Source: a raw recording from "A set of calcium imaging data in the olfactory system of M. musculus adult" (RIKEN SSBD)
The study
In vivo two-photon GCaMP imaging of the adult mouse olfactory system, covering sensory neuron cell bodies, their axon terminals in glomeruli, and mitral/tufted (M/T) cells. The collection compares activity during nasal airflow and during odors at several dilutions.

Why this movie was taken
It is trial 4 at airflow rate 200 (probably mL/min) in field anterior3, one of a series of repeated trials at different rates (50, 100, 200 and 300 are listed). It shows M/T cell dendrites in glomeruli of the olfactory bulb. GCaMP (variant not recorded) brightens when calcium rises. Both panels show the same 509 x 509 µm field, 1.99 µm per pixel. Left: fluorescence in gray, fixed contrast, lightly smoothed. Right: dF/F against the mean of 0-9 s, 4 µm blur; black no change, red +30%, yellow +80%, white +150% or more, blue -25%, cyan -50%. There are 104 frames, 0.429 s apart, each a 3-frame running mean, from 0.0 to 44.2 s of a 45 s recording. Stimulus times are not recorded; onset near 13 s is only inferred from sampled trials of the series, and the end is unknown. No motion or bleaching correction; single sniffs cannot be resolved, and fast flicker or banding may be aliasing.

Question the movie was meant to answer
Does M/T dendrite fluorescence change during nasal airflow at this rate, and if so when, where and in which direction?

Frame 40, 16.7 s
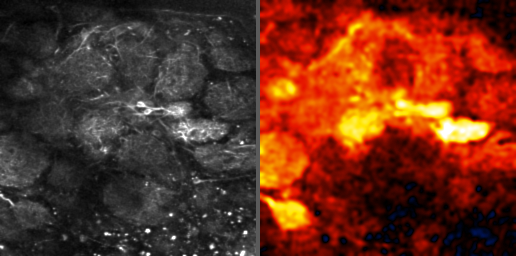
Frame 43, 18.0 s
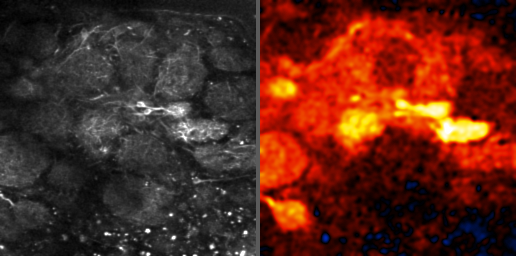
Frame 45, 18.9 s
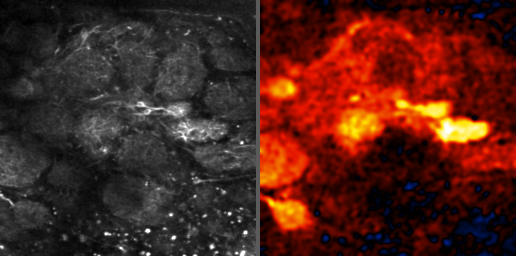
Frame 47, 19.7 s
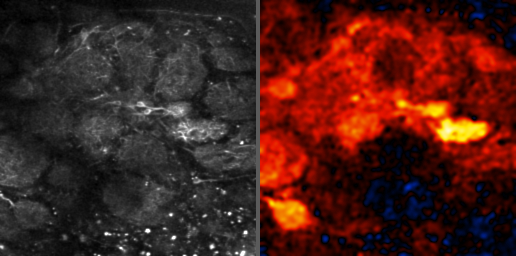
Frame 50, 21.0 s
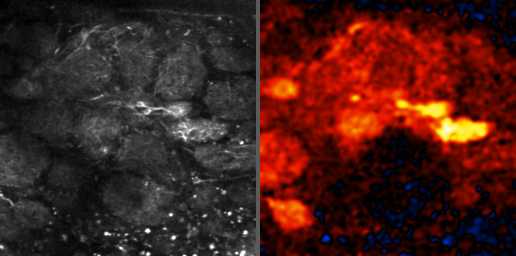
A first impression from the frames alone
One local region stays below baseline through most of the airflow period. Negative signal gathers at nearly the same lower-right place from about 16.3 s and is still there at 17.6, 19.7, 20.2, 21.0, 22.3, 22.7 and about 24.0 s, while most of the field is excited. It lies at or very near the patch that rose by 7-9% just before onset (12.0-12.9 s). The notes called the lower negative signal scattered specks, but its persistence in place for over 7 s and weakening after airflow make it the best candidate for airflow-locked suppression of ongoing activity. Inhibition recruited by active glomeruli, or lost spontaneous input, could cause it. Bright puncta moving slightly or leaving focus is the main alternative.

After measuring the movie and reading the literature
One small olfactory-bulb patch dims during nasal airflow
While air flowing through a mouse's nose brightens most of the imaged bulb, one roughly 40-micrometre patch falls about 6-8% below its resting brightness after a brief initial rise in all six trials examined, and recovers seconds after the flow appears to stop; why it dims is untested.

The tests that would show suppression of neural activity directly are missing: no calcium-insensitive or vessel signal, no axial motion measure, no airflow-free movie. The one indirect test available, whether the patch's own spontaneous brightenings share the dip's footprint, is clear in 1 of 6 trials and borderline overall (4.9% of null).

What is seen is solid. Most of the field brightens with airflow, but one patch about 40 um across at the lower right, after a brief initial rise, falls below rest. In the main movie it is -2.7% at 16.3 s, about -7% by 18 s, deepest (-10.8%) at 24.5 s, and back near rest at 29.6 s. The first reader saw the dip and its frames correctly, but it does not weaken straight after airflow: it is deepest around the apparent end and recovers over several seconds.

The late dip is present in 6 of 6 trials, -5.7 to -8.1%. In 5 of 6 it is the lowest disk of the field (0 of 938 elsewhere lower); at rate 50, 49 of 938 are lower. Drift is small and does not reverse with recovery, unregistered data agree, and bright puncta change by less than 1%. The running mean and blur lower time and space resolution and could not make a seconds-long dip at one place in six files; the first reader's excerpt of frames was not the cause either, since all 104 frames were measured. A 0-9 s baseline adds drift in two trials that end 4-5% low.

Several measurements go the other way. Puncta pixels dip more than diffuse tissue in the main movie. The harshest mask removes the dip at 300. Brighter pixels lose more, as a blood-volume change would produce. Resting variability is only modestly high. The early rise is no larger than in a wider surround, so it may be scattered light.

Suppression of calcium in one glomerulus or tuft remains the best account, at about 60%. That the patch is a glomerulus, that spiking falls, and that inhibition causes it are all untested. Depth is similar at 50, 200 and 300, but with one trial each at 50 and 300 no rate claim is made.

Nearest opened paper: PMC6597857, where clean-air inhalation suppresses sparse M/T cells. Left as new is a sustained dip of one repeatable glomerulus-sized patch. The likely source, Iwata 2017, could not be read, and it may already show this. One field, one animal: a well-repeated new case of a known kind.

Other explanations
1. Local blood-volume change (absorption or displacement), about 20%. For: slow onset, trough at or after apparent end, recovery over several seconds; dimming scales with local brightness (dF = 0.62 - 0.078 F, r -0.61), as would a multiplicative loss; spontaneous-event match weak in 5 of 6 trials. Against: bright puncta about 37 um away do not dim; no equally compact dip at strongly active glomeruli. No vessel signal to test it. 2. Undershoot or adaptation after weak excitation, about 12%. For: a rise precedes the dip in 6 of 6. Against: the surround rises as much with less dip. It would still be a real calcium fall. 3. Puncta motion or local axial shift, about 6%. For: isolated negative specks elsewhere (x 148, y 187); puncta pixels in the patch dip more; harsh mask abolishes the dip at 300. Against: unregistered and registered dips agree, bright puncta are stable, the dip recovers. Local axial tilt was not measurable. 4. Bleaching or baseline choice, about 2%: adds to 200_3 and 50_3, but disk minus ring recovers to about -2% in both.

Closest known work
Nearest opened: PMC6597857 (Short and Wachowiak 2019), passages: GCaMP6f two-photon; some mitral and superficial tufted cells show phasic suppression linked to inhalation of clean air alone, suppression in 21 of 231 sTCs and 2 of 89 MCs, sparse in a field. Same: odorless air can suppress sparse M/T elements. Left as new: a sustained, seconds-long dip of one glomerulus-sized patch, repeated at one place in 6 trials. PMC11908152 (2025 preprint), passages opened: M/T glomeruli suppressed by odor, growing with excitation; differs in stimulus. PMC3027679, passages opened: rat M/T units with suppressive respiration-locked patterns across nasal flow rates; spikes, not glomeruli. PMC5179112, passages opened: stimulating some glomeruli inhibits M/T firing below respiratory levels. PMC12506969, passages opened: airflow discrimination and the bulb inhibitory network. Tried, not open: PMC6474342 (Economo 2016), PMC6596515 (Wu 2017, airflow patterns).

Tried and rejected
Seed-correlation map of quiet periods: circular through smoothing, not used. Event footprints chosen by eye: superseded by the rule-based test, which is borderline. Flow-independence of the dip: not claimed. Background-subtracted dim puncta: too noisy. Single-trial scan including edges: 50_3 is topped by the dim upper-left corner (-19%), not followed up. Large lower glomerulus as a second suppressed region: late values near zero except -6.4% in 50_3, not pursued.

